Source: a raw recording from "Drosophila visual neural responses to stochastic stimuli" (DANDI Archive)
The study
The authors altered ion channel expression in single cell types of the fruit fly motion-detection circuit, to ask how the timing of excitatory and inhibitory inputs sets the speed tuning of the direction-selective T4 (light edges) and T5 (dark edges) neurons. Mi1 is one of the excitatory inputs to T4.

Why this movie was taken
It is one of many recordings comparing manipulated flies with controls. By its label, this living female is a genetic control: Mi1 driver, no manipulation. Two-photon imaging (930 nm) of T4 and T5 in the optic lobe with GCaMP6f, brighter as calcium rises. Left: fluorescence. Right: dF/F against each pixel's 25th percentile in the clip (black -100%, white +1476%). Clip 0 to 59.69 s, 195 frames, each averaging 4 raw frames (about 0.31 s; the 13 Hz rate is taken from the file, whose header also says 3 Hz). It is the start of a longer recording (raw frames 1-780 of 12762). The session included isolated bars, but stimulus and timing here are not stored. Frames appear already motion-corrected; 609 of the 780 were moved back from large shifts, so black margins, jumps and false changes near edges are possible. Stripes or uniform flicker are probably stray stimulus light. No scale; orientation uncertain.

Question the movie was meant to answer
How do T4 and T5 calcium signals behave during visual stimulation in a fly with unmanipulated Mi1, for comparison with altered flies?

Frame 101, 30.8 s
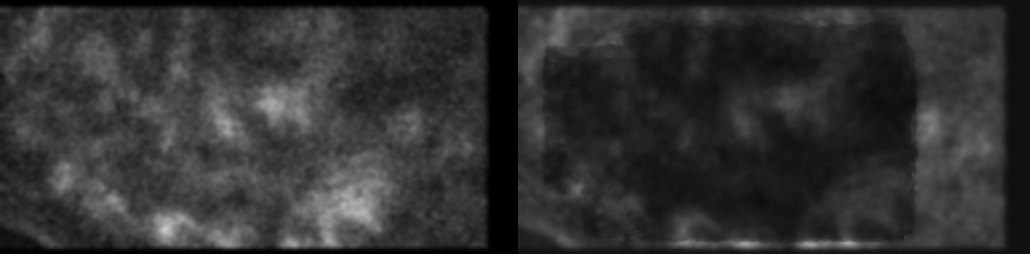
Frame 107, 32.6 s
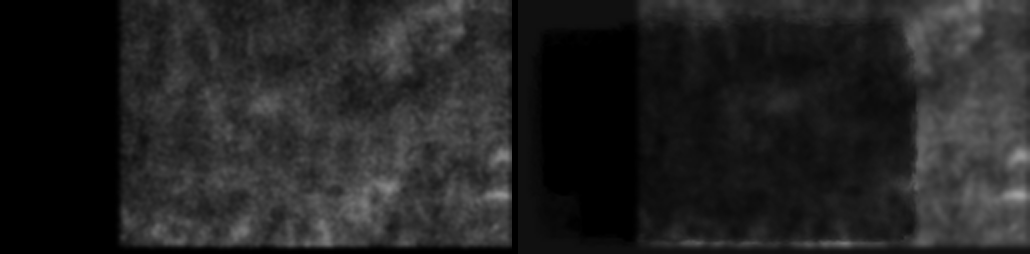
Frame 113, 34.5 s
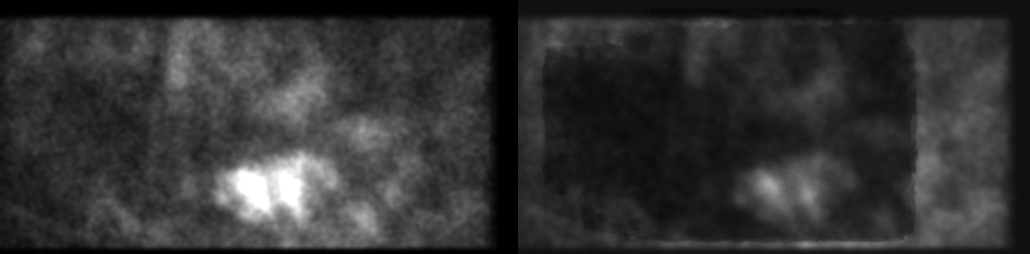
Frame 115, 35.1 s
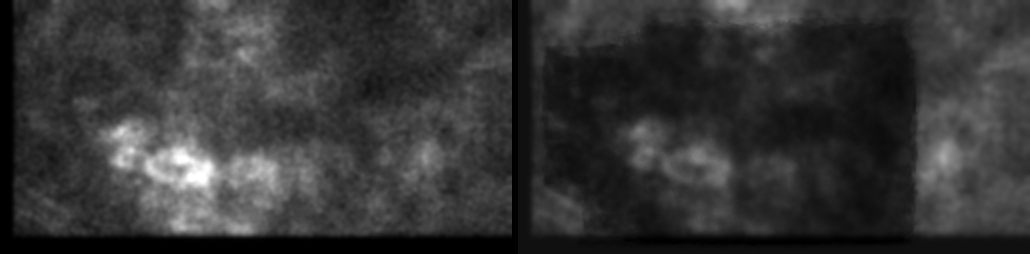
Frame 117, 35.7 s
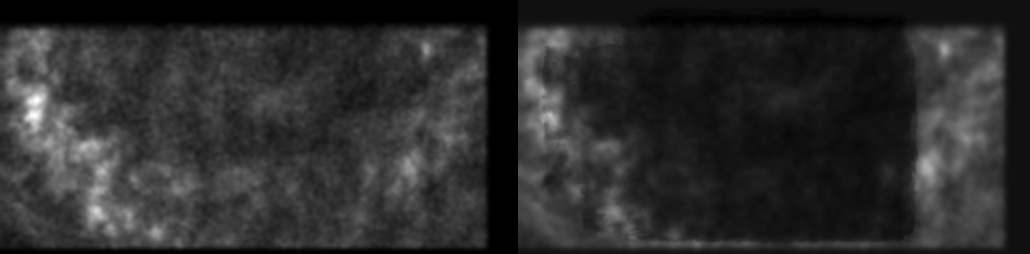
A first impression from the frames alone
A lasting registration offset begins exactly between the forward and reversed waves and may create the apparent neurite separation. Seen in frames: the dim central patch sits about one third of the way across the fluorescence panel before 30.5 s and about half way across after 30.8 s. The central pair and the hook are displaced by a similar amount, roughly a fifth of the panel. The tissue landmarks therefore move with the field and are not held in place. Both forward waves precede this step and both reversed waves follow it. Inference: if the wave maps behind my summary (same-direction 0.53 and 0.41, opposite -0.36 to 0.06) were compared in registered coordinates, the step alone could lower the opposite-direction correlations. By eye, relative to the central patch, the 11.7 s entry groups fall close to the lower end of the curved chain of 35.7 s. This weakens the summary's reading of direction-specific layers. It also explains the raised dF/F in the side strip, which was black for about half the clip.

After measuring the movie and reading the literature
Sideways image jump is real, separation survives it
Halfway through this recording of one fly brain the processed image jumps sideways by almost a quarter of its width and spoils part of the brightness-change display, but after the jump is undone the two waves travelling one way still fail to match the two travelling the other way.

Limits first. Focal depth, stimulus direction and the deposited raw file could not be tested. In this one fly both forward waves precede the jump and both reversed waves follow it.

T4 and T5 are the fly's first motion-direction detectors, and terminals tuned to different directions lie in different layers. Here two activity waves sweep left to right (about 12 and 25 s) and two right to left (about 34 and 47 s). An earlier summary read their different positions as direction layers. The first reader objected that the picture shifts between the pairs.

The shift is real. Landmarks before frame 100 must move 59-60 px, 23% of the field, to match those after. Frame 100 is a double exposure. The image border jumps by about the same amount, so the processing changed, not the brain. None of five other movies shows it.

Averaging four raw frames explains the double exposure but not the lasting step. Preparing the clip may have produced the step itself: 609 raw frames were "moved back", and the borders suggest an already cropped canvas was moved as a block (inferred). The clip is 780 of 12762 raw frames, so later steps are unknown.

The false dF/F strip is confirmed: blank in 53% of samples, zero baseline, displayed change from -1% to +336%, about equal in both halves after alignment.

The claim that the step may create the separation is largely not supported. A 60 px offset can destroy a true match, but undoing it does not unite the waves. In peak maps both same-direction pairs match (0.61, 0.56; above a spatial null) and none of four opposite pairs does (-0.28 to 0.13). The best test crosses no step: activity in frames 101-104 resembles the forward waves from before the step (0.67, 0.41), not the reversed waves of its own half (0.12, -0.08). That is one event of unmeasured direction. The bands also differ vertically, y 112 against 86-90, and no vertical registration error is found in 41 wave frames searched to 45 px.

Against this: in 2 of 12 settings the order reverses, the F1-R1 average maps improve once aligned, and four other post-step events do not sort cleanly. So the step altered single values, and the separation is seen for four waves only. Its cause, including the known direction layers (PMC5047565), is untested.

The finding is a quality warning: shift frames 1-99 by about +60 px before any map or dF/F from this clip. It is not new biology. The source paper could not be read.

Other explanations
1. The step alone creates the separation (first reader). For: 60 px is enough to destroy a match, and one of four opposite pairs (F1-R1) improves in mean maps after alignment. Against: 0 of 4 opposite peak pairs beat the null; frames 101-104 differ from the reversed waves with no step between; the gap is vertical. About 4%.
2. The brain really moved 60 px at 30.5 s. Against: the border moves too, and frame 100 holds a ghost of the same scene. About 2%.
3. A vertical registration error of about 28 px during waves only. For: F1-R1 reaches r 0.65 if shifted by 28 px. Against: with the search widened to +/-45 px, all 41 wave frames fit at -4 to +6 px, and the pooled low-percentile images of all four waves fit at -2 to +3 px (r 0.67-0.80). About 2%.
4. A different focal depth in the two halves or during waves. For: the brain moves tens of px during frames 39-42. Against: quiet template r 0.88; frames 101-104 after the step match the pre-step waves; the 8 s group recurs at 57 s. Not testable without z data; about 10% as a contributor.
5. Chance or map recipe. For: 2 of 12 settings reverse the order; only four waves. Against: 10 of 12 agree. About 5%.
6. Saturation, bleaching or display scaling as the cause of the strip. Against: baseline exactly 0 with 53% blank; the excess goes on alignment. Below 2%.

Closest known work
Nearest for the artefact: PMC6305597 (opened at passages) shows registration settling at a wrong local maximum after large shifts and counts errors over 10 px. Same: gross registration error. Differs: per-frame failures, no lasting block offset, no fly data.
Nearest for the bands: PMC5047565 (opened at passages) shows T4/T5 terminals active in specific lobula-plate sublayers for the four cardinal directions. Same: different places for different directions. Differs: known gratings; here stimulus and layer are unknown.
PMC5559509 (opened at passages): sudden position jumps may be misread as activity and are removed by registration. Differs: here the processing itself jumps.
PMC4754735 (opened at passages): registered frames carry a non-overlapping black rim. Same: black margins; no dF/F consequence in the passages read.
PMC9142688 (opened at passages): rigid and warp correction with updated templates; related method.
PMC7318612 (search result only): z-motion artefacts; bears on rival 4.
LEFT AS NEW: no biology. Only a quality note specific to this clip.

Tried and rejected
- The earlier maps (0.53, 0.41, -0.36 to 0.06) could not be reproduced exactly: their recipe is unknown. Mine use frames 38-47, 78-87, 109-119, 149-158.
- Mean maps are weaker: block-corrected same-direction 0.29 and 0.03; quiet-structure 0.39 and 0.25.
- The lateral-offset scan has no common peak near 60 px for the opposite pairs; the F1-R1 mean map does peak there, at 0.33.
- F2-R2 fell after alignment (peak 0.06 to -0.23/-0.28); not claimed as a true anti-match, since it lies inside the null.
- Other post-step events do not sort cleanly into the two groups: frames 176-180 (F 0.42/0.15, R 0.21/0.14), 160-167 (F -0.02/0.26, R 0.00/0.14), 172-175 (F 0.17/-0.03, R 0.06/0.23), 121-126 (F 0.20/0.34, R -0.09/-0.23).
- Entry groups (11.7 s) against the chain (35.7 s): r 0.49, top-20% overlap 210 px against 119 expected, but median y 112 against 94. The reader's "close" is partly right: neighbouring and partly overlapping.
- The +/-15 px search of a check could not have found a 28 px error; it was rerun at +/-45 px.
- One script crashed at its last line after printing the results used.

